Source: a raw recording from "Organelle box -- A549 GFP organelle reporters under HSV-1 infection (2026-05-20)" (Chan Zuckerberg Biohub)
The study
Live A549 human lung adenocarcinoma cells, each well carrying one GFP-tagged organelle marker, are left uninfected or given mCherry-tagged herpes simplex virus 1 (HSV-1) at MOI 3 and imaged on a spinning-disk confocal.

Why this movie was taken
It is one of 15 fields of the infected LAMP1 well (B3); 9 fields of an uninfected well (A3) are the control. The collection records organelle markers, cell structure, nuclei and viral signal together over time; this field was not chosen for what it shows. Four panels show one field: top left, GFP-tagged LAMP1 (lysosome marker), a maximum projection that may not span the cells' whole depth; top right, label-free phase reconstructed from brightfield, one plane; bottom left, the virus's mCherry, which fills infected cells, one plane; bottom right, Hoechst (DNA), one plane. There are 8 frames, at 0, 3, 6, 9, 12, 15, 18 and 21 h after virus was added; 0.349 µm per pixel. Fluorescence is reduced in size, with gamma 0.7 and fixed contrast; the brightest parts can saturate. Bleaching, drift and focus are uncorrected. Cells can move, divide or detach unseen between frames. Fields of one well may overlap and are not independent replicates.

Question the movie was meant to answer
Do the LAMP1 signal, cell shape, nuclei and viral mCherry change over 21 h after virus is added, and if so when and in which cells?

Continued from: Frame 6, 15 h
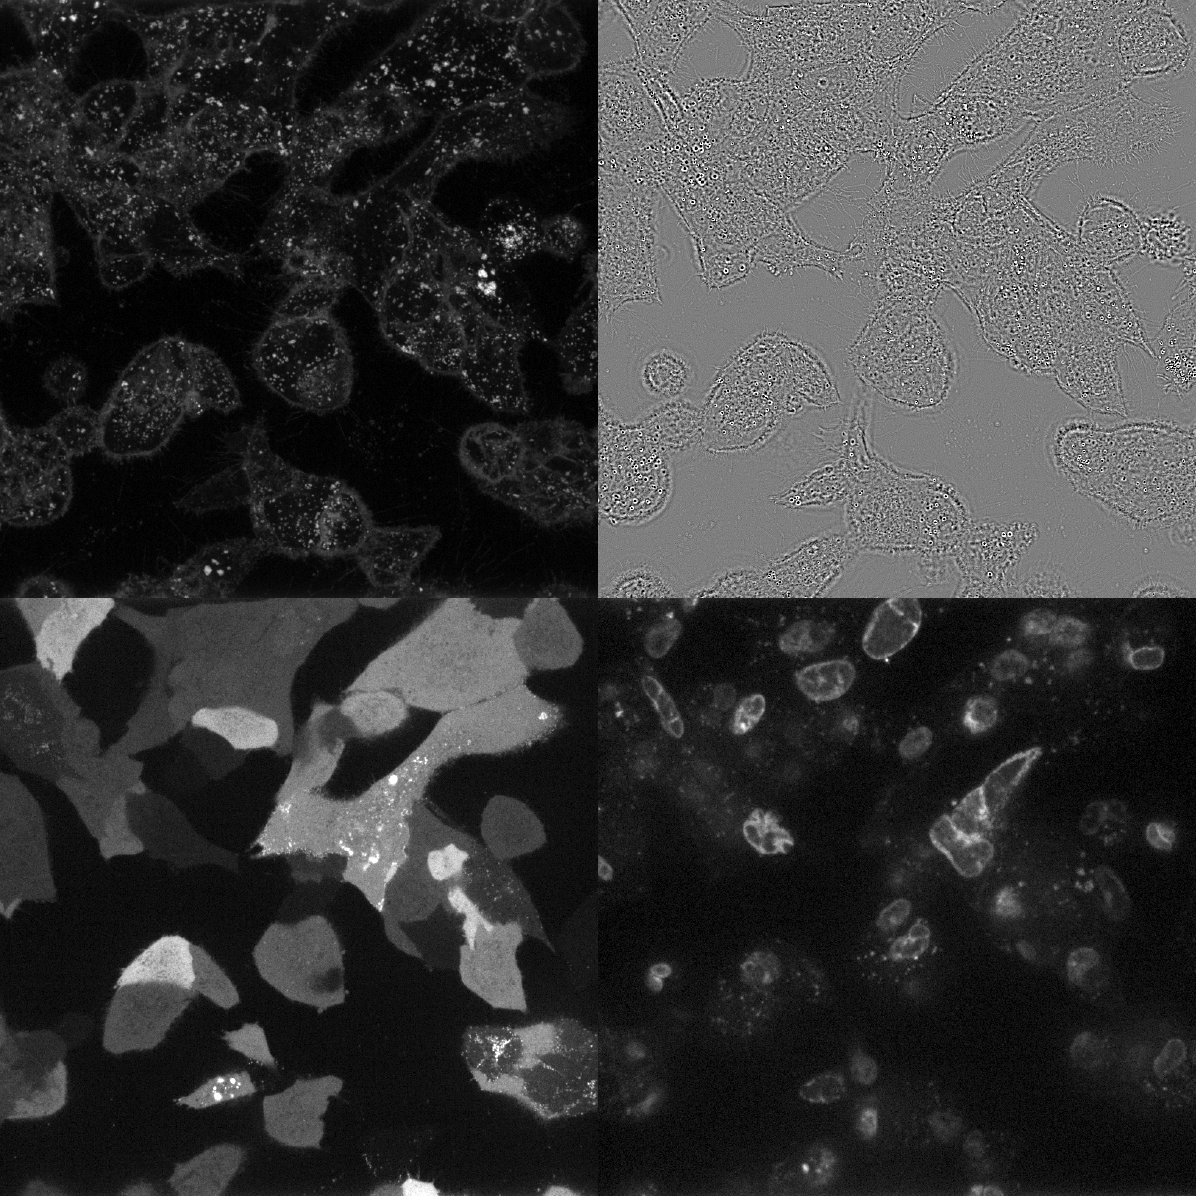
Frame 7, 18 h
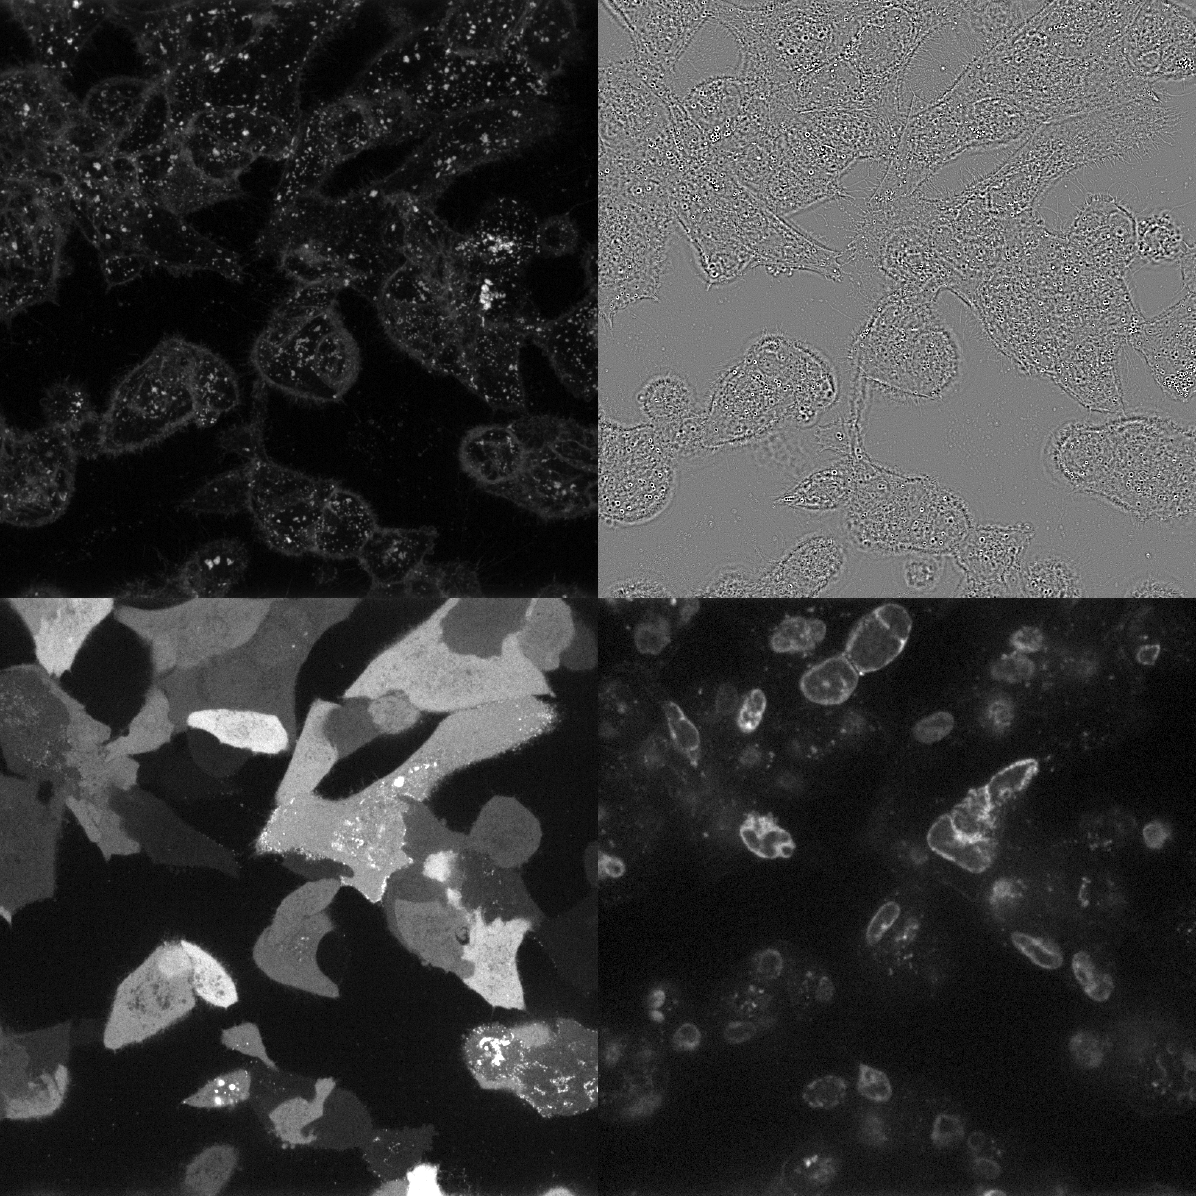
Infected cells keep accumulating viral protein, while the sheet's retraction has slowed: the gaps are no wider than at 15 h and most cells remain attached. mCherry brightens in several upper cells and the oval cell near them, and weak signal appears in cells near the bottom edge, so late onset continues. In the lower-left group, three unequal mCherry areas have become two: the dimmer one has doubled in brightness and covers two rimmed nuclei, and the right-hand one is now brightest. Cells sliding over each other would fit, as would partial cytoplasmic mixing; a LAMP1-marked border still separates the two. The larger one has many small mCherry-excluding spaces, which tend to lie where LAMP1 is bright, so many are probably lysosomes excluding cytosolic protein.

In the elongated central cell, mCherry puncta now line the lower margins more densely. This could be viral material reaching the surface, since HSV-1 is released at cell edges in other cells, but aggregates or retraction would also fit. The foci in the round lower-right cell have merged into larger clumps and partly coincide with LAMP1, so some viral protein there may be in endolysosomes, although folded membrane would look similar.

Chromatin stays marginated, and the central cell's nucleus is more convoluted. LAMP1 bodies look coarser in several upper cells, and the right-hand cluster persists, but most lysosomes remain scattered, so there is still no common collapse.

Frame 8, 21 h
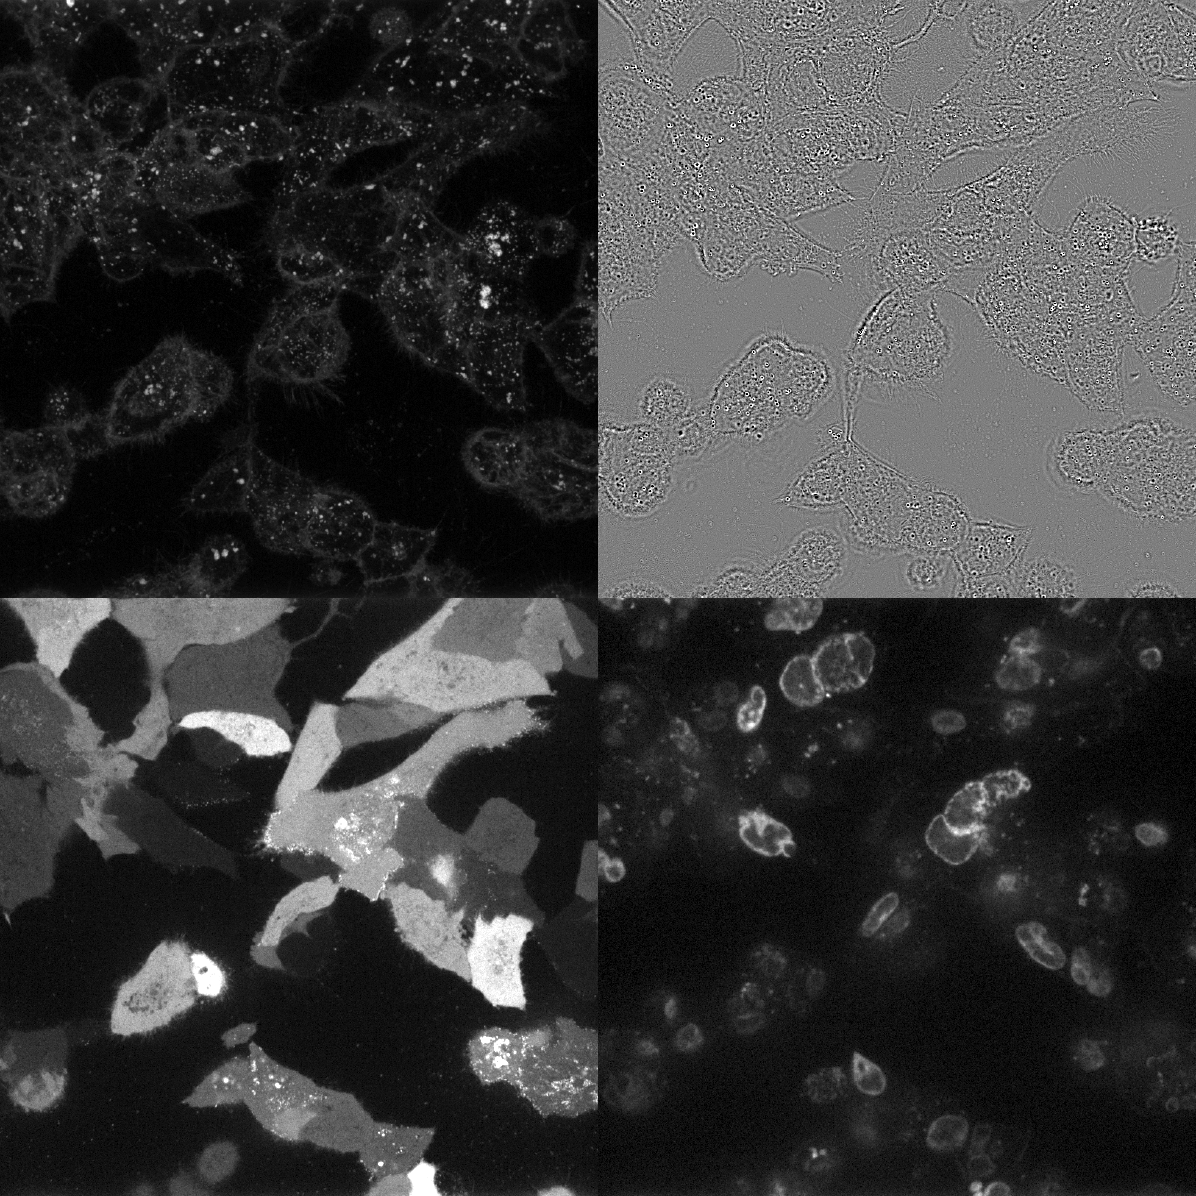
Infected cells are now contracting and redistributing viral protein, with few newly positive cells. The smaller cell of the lower-left pair has shrunk and brightened, so concentration of mCherry probably adds to any new synthesis. An upper cell has withdrawn, leaving a branched strand, though most cells remain attached.

In the central cell, mCherry foci have gathered over its lobed, rimmed nucleus, while puncta still line its edges. Near the bottom, cells that were faint at 18 h have risen about threefold and now form a more even, connected area with scattered foci. HSV-1 fusion glycoproteins can join neighbouring cells, but LAMP1-marked borders still run between these cells and the steady part of the brighter neighbour has not dimmed as dilution would predict, so new synthesis, overlap or shape change fits at least as well as mixing.

Separate LAMP1 puncta have become sparser within the cells and more of the signal lies in coarse bodies, including central ones in the larger lower-left cell and the persistent right-hand cluster. Uninfected fields dim as well, so bleaching explains much of the fainter LAMP1, but their puncta stay as dense and as fine. Lysosomes are therefore probably being lost, merged or moved out of the imaged depth as infection advances, more gradually than the changes in mCherry, chromatin and adhesion and without a common collapse toward nuclei.

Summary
HSV-1 delivers its genome to the nucleus, expresses and copies it there, and uses cytoplasmic membranes to complete new virions. In this A549 sheet, mCherry was at background at 0 and 3 h, faint in a few cells at 6 h, and present in about a third of the cell area at 9 h, two-thirds at 12 h and nine-tenths by 15 to 18 h, at very unequal levels. From 9 h, infected nuclei showed chromatin rims around dim interiors, the pattern known when viral replication compartments expand [PMC6832731]. Over the same hours the cells retracted: their cover of the field fell from about 95% at 6 h to 80% at 9 h and under 60% from 15 h, and some rounded. mCherry foci, confined to a few cells at 9 and 12 h, became prominent from 15 h, and by 21 h some cells had contracted. Lysosomes stayed scattered without a common collapse, but LAMP1 puncta grew sparser and coarser, with enlarged bodies in some cells from 12 h. The sequence fits staggered productive infection, but neither DNA replication nor virion release was measured directly.

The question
The movie answers it largely, with the control. mCherry changes from 6 h in a few cells and from 9 to 12 h in most. Cell shape changes clearly by 9 h, with mCherry-dark cells also bordering gaps. Nuclei change from 9 h, mainly in positive cells, though one plane misses many. LAMP1 changes later and more gradually: by 21 h puncta per cell area had fallen by a quarter to about 60%, depending on the detection threshold, and more signal lay in large bodies. A second infected field behaved the same way. Two uninfected fields filled in from about 70% to 87 and 95% cover, kept textured nuclei and background mCherry, and kept their puncta as dense and fine, so retraction and lysosome coarsening are probably due to infection. LAMP1 dimming alone is not, because uninfected cells dim too. Those fields began less crowded, rounding could move lysosomes out of the imaged depth, and 3 h sampling blurs onset times.

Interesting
1. Near the bottom, cells that were faint at 18 h matched their neighbours in a connected area by 21 h, and in the lower-left group three unequal areas became two between 15 and 18 h. Fusion through viral glycoproteins is possible, but LAMP1-marked borders remain in both places and syncytia usually need mutations that dysregulate viral spread [PMC5962101]. Confidence is low; mixed cells carrying different cytoplasmic labels would test it.

2. mCherry foci form in only some strong expressers. In the central cell they gather over the nucleus and do not coincide with LAMP1; in the round lower-right cell they partly do. There may be two kinds, aggregates or assembly sites and material in endolysosomes. The foci are certain but their identity is not; three-dimensional imaging with capsid, glycoprotein, Golgi and lysosome markers would separate these.

3. A condensed chromatin mass at 0 h became a rosette nucleus that persisted, stayed mCherry-dark through 12 h, and showed rims and weak mCherry at 15 h. Failed mitosis may have delayed infection, but a low virus dose explains it equally well. Confidence is low from one cell; tracking a cell-cycle reporter, with and without mitotic arrest, would test it.

